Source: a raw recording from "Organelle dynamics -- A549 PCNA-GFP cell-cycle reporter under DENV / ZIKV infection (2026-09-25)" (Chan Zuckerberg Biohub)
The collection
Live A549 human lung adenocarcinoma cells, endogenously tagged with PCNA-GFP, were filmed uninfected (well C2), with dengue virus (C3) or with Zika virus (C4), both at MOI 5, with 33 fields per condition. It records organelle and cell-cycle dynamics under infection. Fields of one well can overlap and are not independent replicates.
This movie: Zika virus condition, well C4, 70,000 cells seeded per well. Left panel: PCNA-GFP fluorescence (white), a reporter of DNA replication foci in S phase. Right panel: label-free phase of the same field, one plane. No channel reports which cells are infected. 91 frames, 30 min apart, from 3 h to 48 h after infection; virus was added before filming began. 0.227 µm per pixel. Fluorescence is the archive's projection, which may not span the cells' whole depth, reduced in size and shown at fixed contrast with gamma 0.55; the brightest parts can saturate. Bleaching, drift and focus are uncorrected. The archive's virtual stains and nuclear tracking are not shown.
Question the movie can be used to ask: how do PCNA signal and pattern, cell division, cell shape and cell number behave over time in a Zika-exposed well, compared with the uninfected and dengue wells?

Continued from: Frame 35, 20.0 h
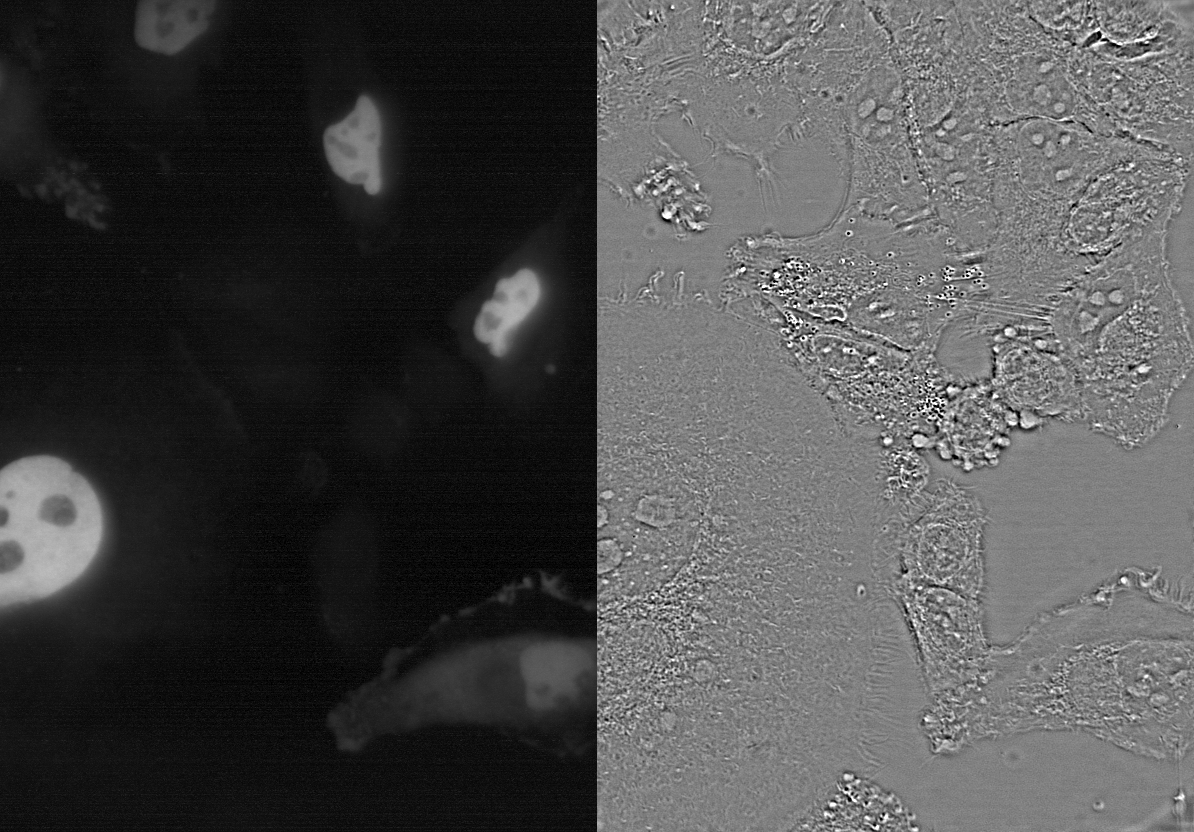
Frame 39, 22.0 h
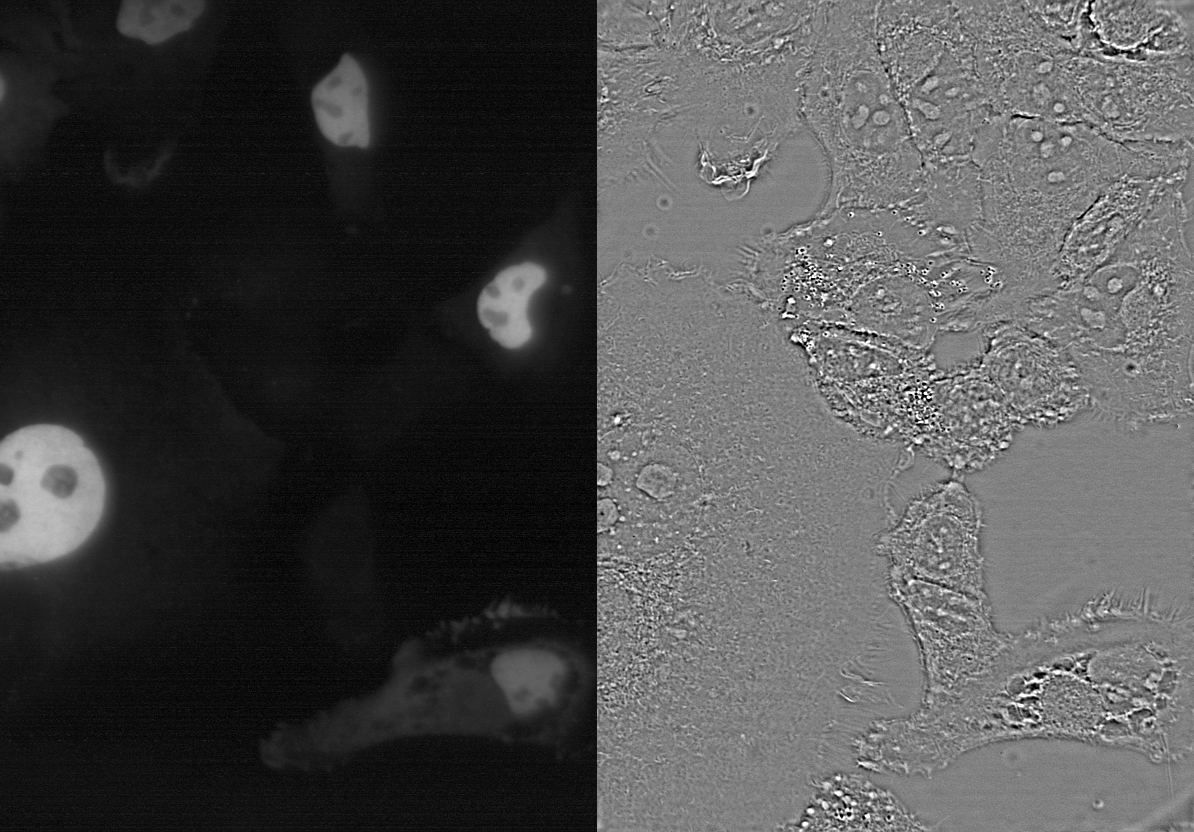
The PCNA-bright marginal cell abruptly vacuolates. Its cytoplasm is only coarsely granular at 21 h, but irregular compartments appear by 21.5 h and ring the juxtanuclear region by 22 h, where PCNA-poor holes show that they exclude cytosol. In other human cells, Zika drives swelling of ER-derived vacuoles, sometimes before death. That is a plausible reading here, alongside osmotic, endosomal or macropinocytic swelling. A rounded PCNA-poor zone beside the nucleus has been there since 16.5 h, soon after mitosis, so it preceded the vacuoles by about five hours; it could be an organelle-rich or viral replication area, but no marker tests this. The cell is still spread and ruffling.

The earlier daughters remain free of foci 14 h after division. The upper nucleus keeps a small spur that shortens, while the lower becomes kidney-shaped, perhaps indented by cytoskeleton or accumulated organelles.

The blebby pair beside the granule-rich cells flattens, supporting division. The blebby upper-left mass changes repeatedly between ruffles and a PCNA-containing lamella, favouring an active cell protrusion over dying fragments. The giant nucleus stays smooth.

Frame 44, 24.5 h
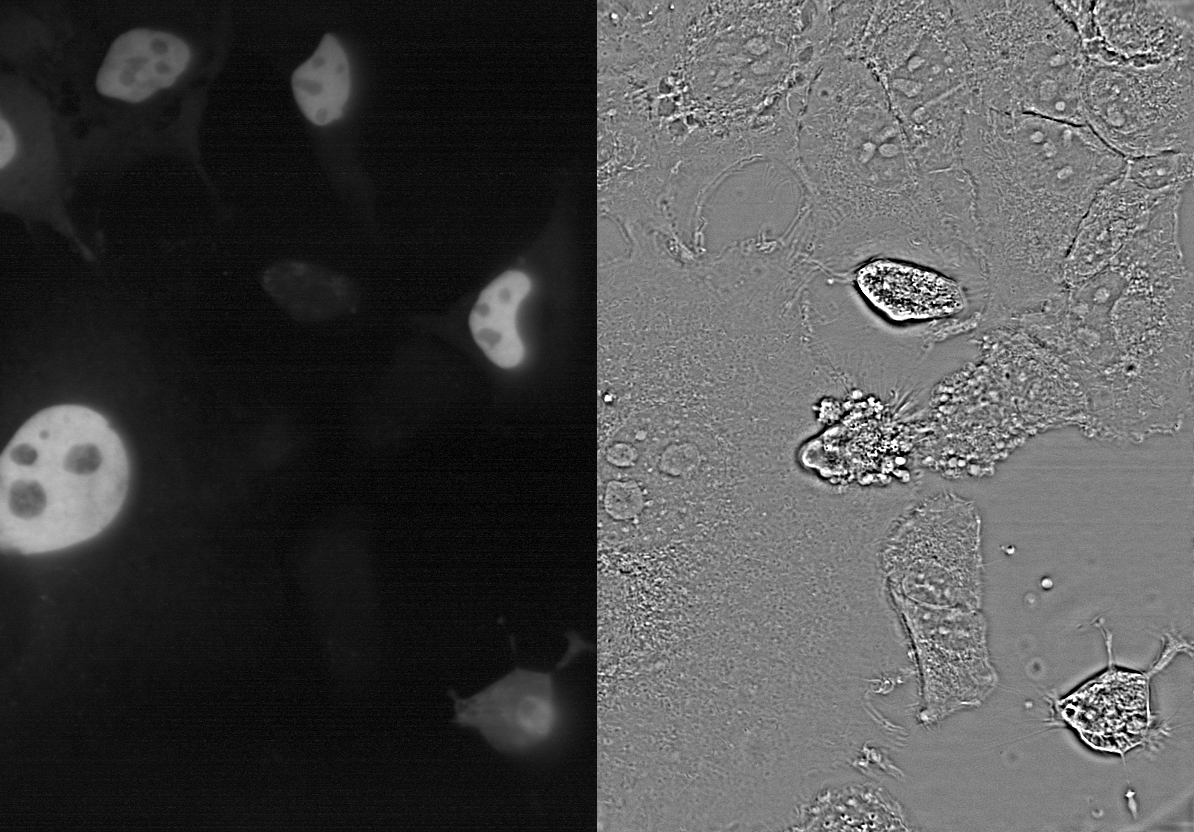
Cells in this field now collapse one after another, probably the first clear wave of death. The PCNA-bright vacuolated cell stays spread until 23 h, then becomes a blebbing ball by 23.5 h with PCNA throughout and no distinct nucleus. It last left mitosis about eight hours ago without visible replication foci, so another mitosis is unlikely. By 24.5 h it is an angular, tethered body with a small brighter PCNA region, perhaps the shrunken nucleus. Retained PCNA argues against gross membrane rupture, and recovery remains possible.

The two granule-rich sisters go in turn. The upper one rounds into a single blebbing body by 23 h, withdrawing along the border that had separated it from its sister, then shrinks to a compact, refractile mass. The lower one stays flat beside the blebby pair until 24 h, then contracts and blebs at 24.5 h. Sisters dying within about 1.5 h of each other, some 15 h after their birth, could reflect a shared inherited state, shared infection or loss of contact; nothing here separates these. The timing fits Zika cytopathic effect, but infection is unmarked.

The blebby pair and other nearby flat cells remain attached. The earlier daughters lack foci 16.5 h after division, and the giant nucleus stays smooth.

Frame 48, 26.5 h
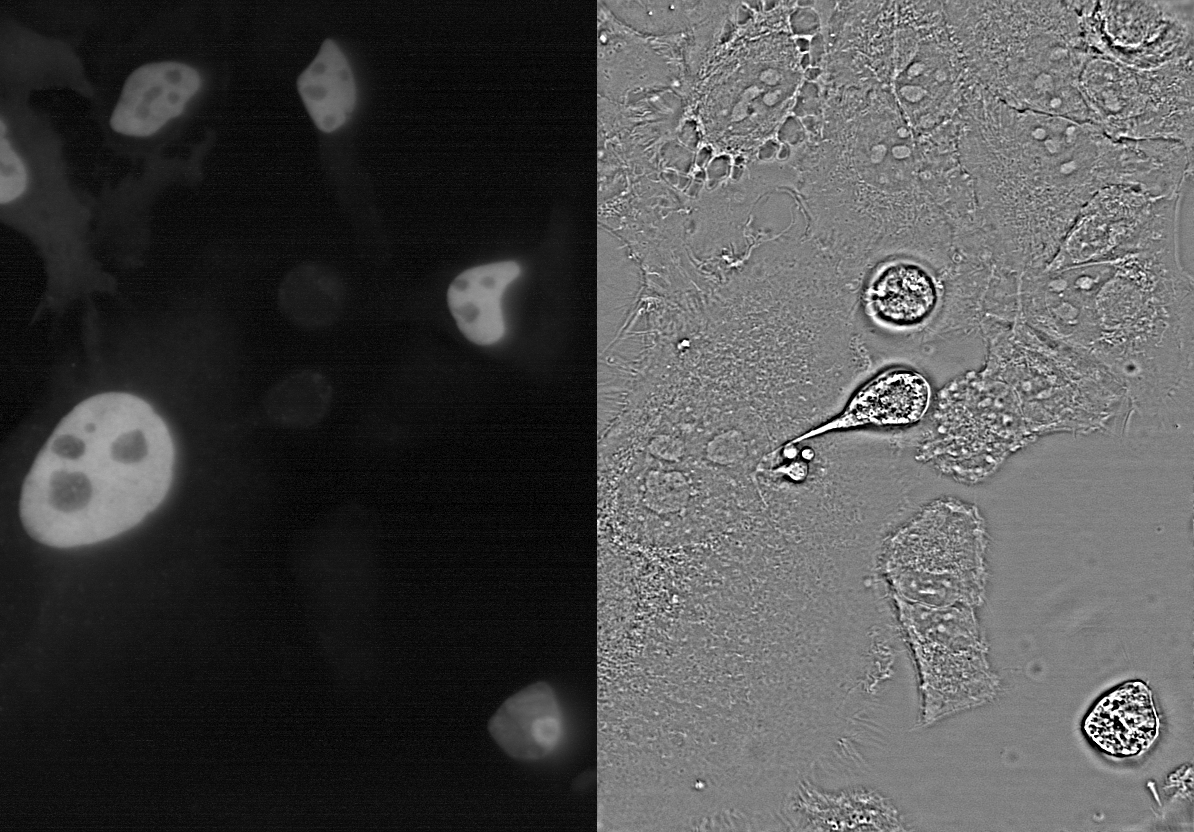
The three collapsed cells fail to respread, which strengthens the case for death over reversible retraction. The PCNA-bright one loses its tethers by 25.5–26 h, yet still holds PCNA in its cytoplasm and a brighter nuclear remnant, so its membrane has probably not ruptured grossly. The upper granule-rich sister shrinks into a smooth sphere without a visible metaphase plate. The lower one blebs vigorously until 25.5 h, then becomes a smooth teardrop on a thin adhesion tether, so both daughters of the granule-rich cell are now lost to the layer. The blebby pair next to them stays flat but granular, so death does not simply spread to every neighbour. Apoptosis is plausible; no marker tests it.

A PCNA-positive upper-left cell develops large, clear compartments around its edge, sparse at 24.5 h and nearly encircling it by 26.5 h. Matching PCNA-poor holes fit swollen vacuoles, or gaps between strands as the cell retracts. Their peripheral position differs from the earlier juxtanuclear vacuoles, so a shared Zika mechanism is only a guess.

The two daughters lack foci 18.5 h after division, the lower nucleus becoming more sharply indented. The giant nucleus stays smooth, and no new division is visible.

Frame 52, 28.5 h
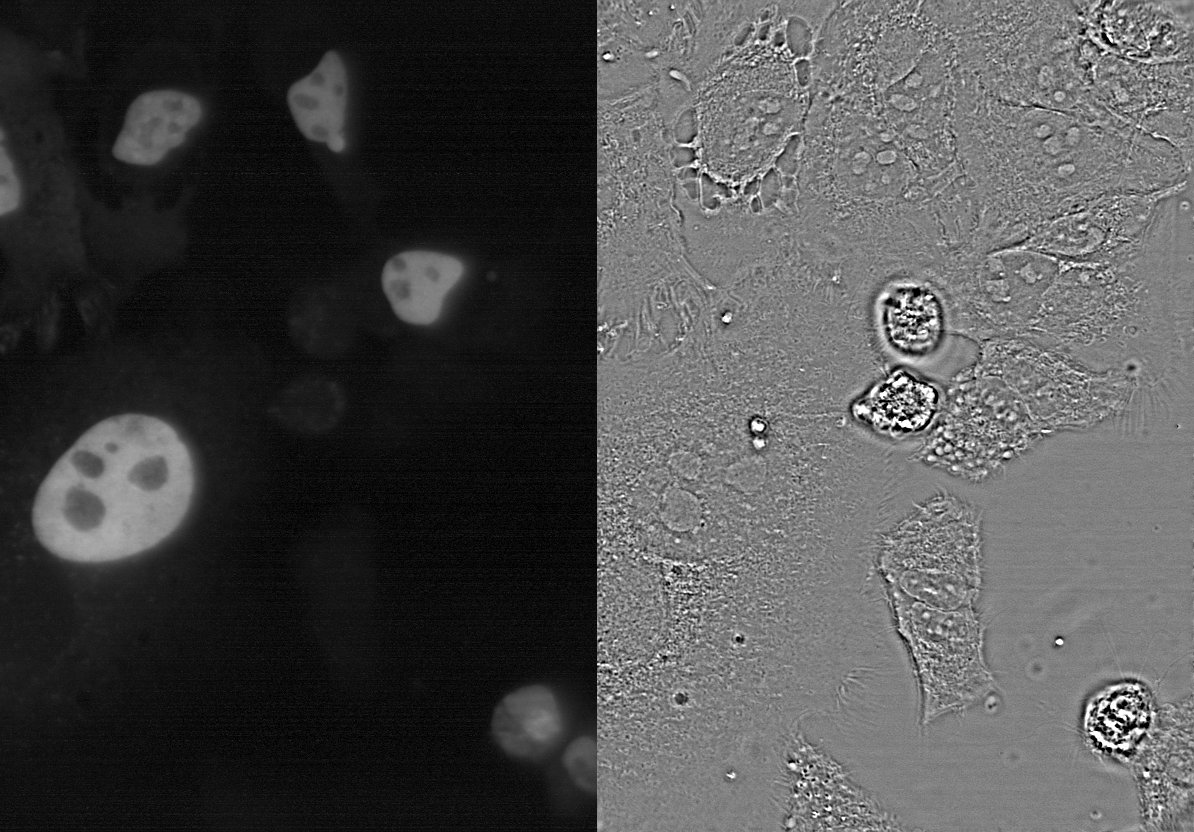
The three collapsed cells stay detached or nearly so, five hours or more after the first rounded, making recovery less likely. The teardrop cell reels in its tether and sheds small membrane beads at the old attachment site by 27.5 h, consistent with residual cortical contraction. The granule-rich sphere becomes oval and coarser. In the PCNA-bright body, the compact nuclear signal gives way to a broader, dimmer patch by 28.5 h; protein redistribution or rotation could explain this, but retained fluorescence still argues against gross rupture. The flat PCNA-positive cell entering beside it is probably a neighbour, not a recovered cell.

The upper-left cell keeps its peripheral compartments, some now wider and separated by radial strands. This tilts the reading toward retraction gaps, though vacuoles remain possible.

The lower daughter's nuclear indentation opens, so it was partly reversible, while its sister's nucleus pushes out a small PCNA-filled bud from 27.5 h, perhaps a local envelope herniation. Neither shows foci 20.5 h after division, suggesting prolonged G1 or quiescence. The giant nucleus remains outside S phase, and I see no new division.

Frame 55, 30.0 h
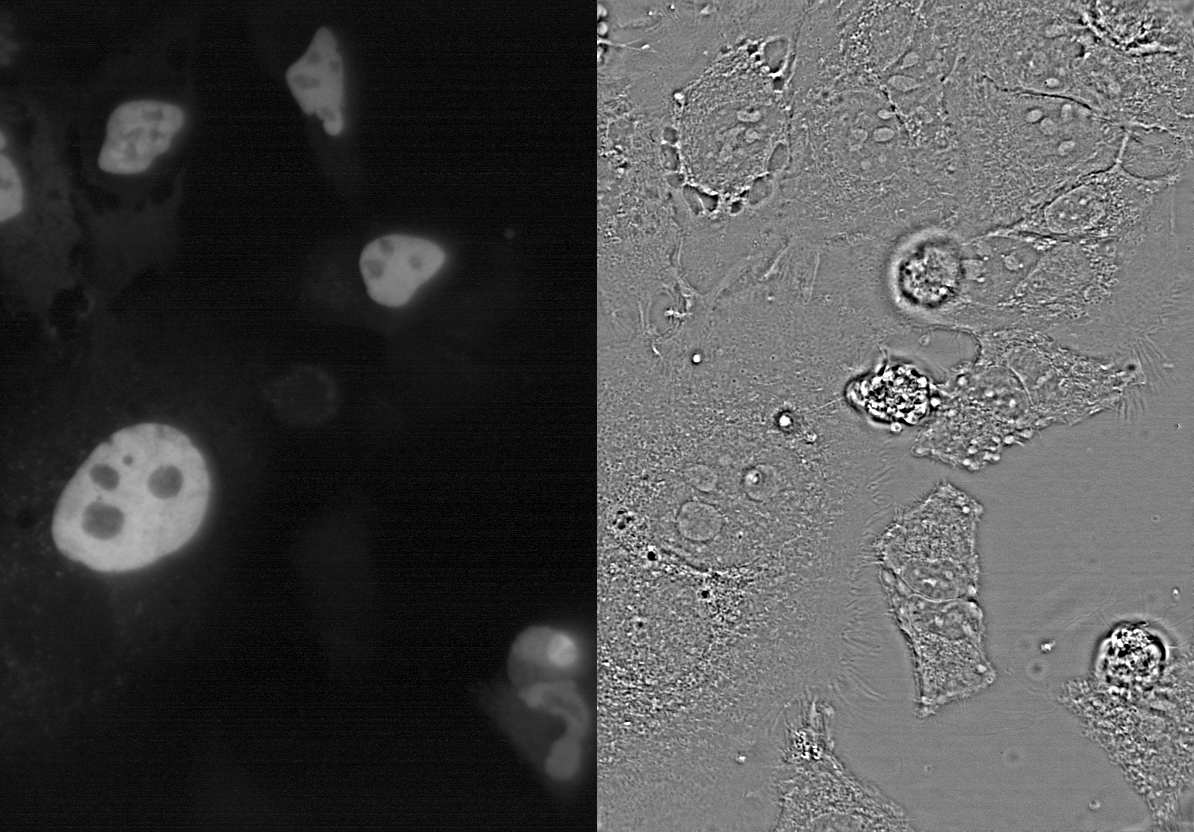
The PCNA-bright neighbour of the collapsed marginal cell spreads in, its nucleus bent into a crescent around a rounded zone and PCNA abundant in its cytoplasm. It shares that cytoplasmic signal with the collapsed cell, so it could be the sister I lost outside the field. In other human cells, Zika-driven cytoskeletal and ER remodelling can bend nuclei around perinuclear replication areas. That is plausible here but untested.

The collapsed cell regains a compact bright PCNA patch by 29 h, so its earlier broadening was probably rotation rather than lasting redistribution. The granule-rich sphere drifts away from the teardrop and out of focus, as expected for a loosely attached cell lifting off. The teardrop becomes knobbly by 30 h, suggesting renewed blebbing or early fragmentation.

The upper daughter's nuclear bud enlarges, favouring continuing herniation or pulling. Neither daughter shows clear foci 22 h after division. The giant nucleus stays smooth but gains small rim notches as dark vesicles gather in its cytoplasm. I see no new division.

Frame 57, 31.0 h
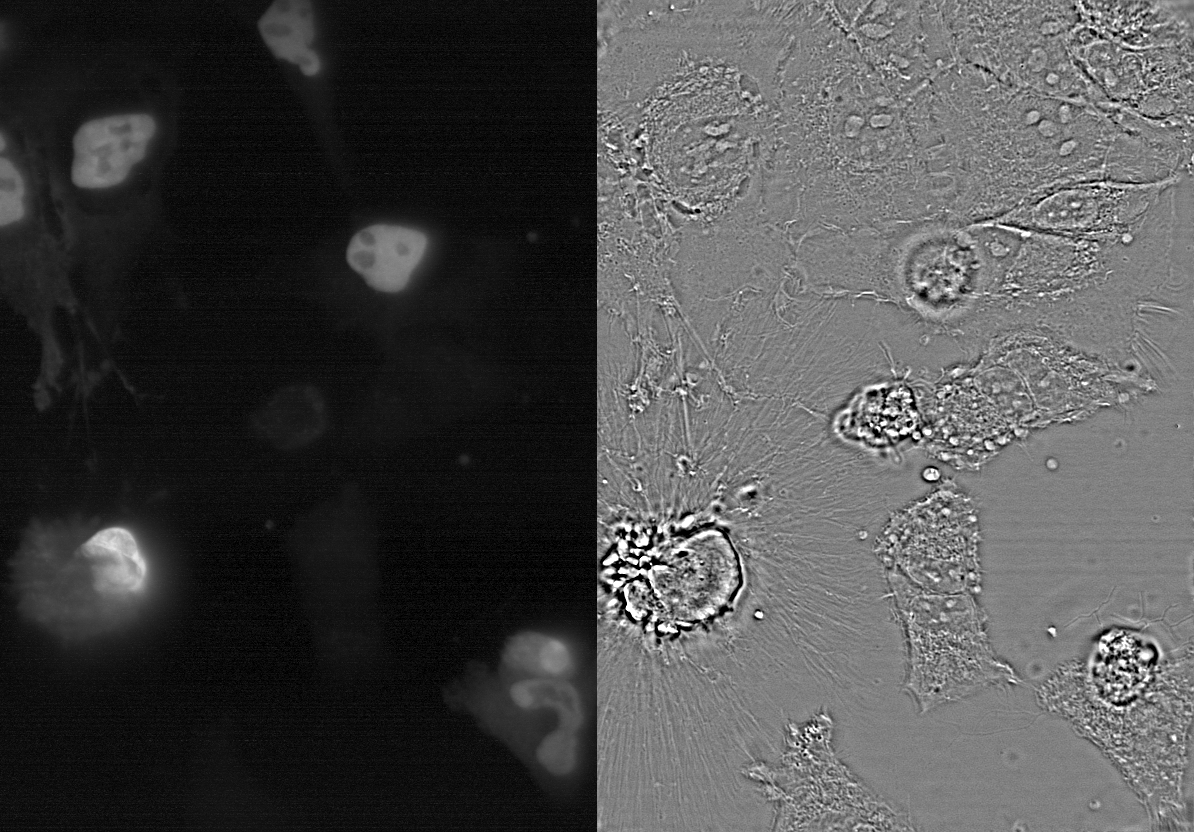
The giant, probably polyploid cell collapses in a single frame interval, the most abrupt event so far. At 30.5 h it is still spread, with small notches along its nuclear rim; by 31 h it has pulled into a dense, blebby mass, leaving a broad fan of retraction fibres. Actomyosin contraction probably outpulled its adhesions. Its nucleus is shrunken and folded, with PCNA brighter, as expected if the same protein is packed into less area. PCNA remains concentrated there although a cytoplasmic haze appears, so this does not look like the dispersal seen at mitotic entry. Early apoptosis is plausible, and the rim notches may have been an early sign, but reversible contraction and a Zika-independent cause remain possible.

The upper-left cell loses most of its peripheral compartments in the same interval, so they were dynamic, whether gaps or vacuoles. A nearby PCNA-containing protrusion reaches along the vacated area. The earlier daughters remain free of foci 23 h after division.

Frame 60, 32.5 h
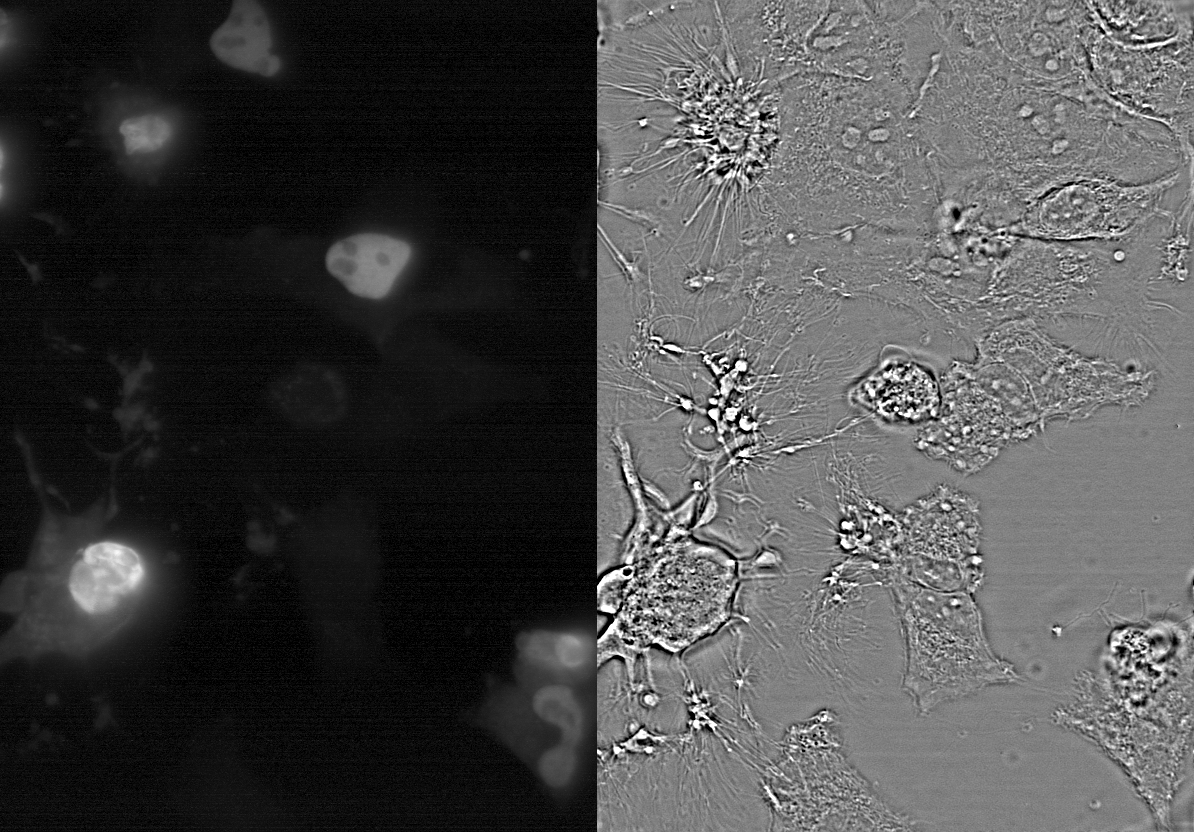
Collapse now spreads to the cells around the giant one. A PCNA-positive neighbour at the left margin becomes a blebbing mass by 31.5 h. The upper-left cell is still spread then, but by 32 h has contracted into a blebby body with radiating retraction fibres. Its nucleus is smaller and crumpled, yet PCNA stays concentrated there, arguing against mitotic entry. Its earlier peripheral compartments may therefore have preceded death. Shared infection, loss of neighbour contacts or local death signals could explain the clustering; none is tested.

The giant cell changes rapidly until 32 h, then slows. Blebbing gives way to an angular body on thick tethers, and beaded fragments containing faint PCNA remain where its margin was anchored, so it is shedding cytoplasm. Its nucleus has become rounder but still creased. Partial respreading is possible, but shedding favours death.

The granule-rich sphere becomes irregular, perhaps fragmenting or lifting out of focus. Both earlier daughters remain spread without foci 24.5 h after division.

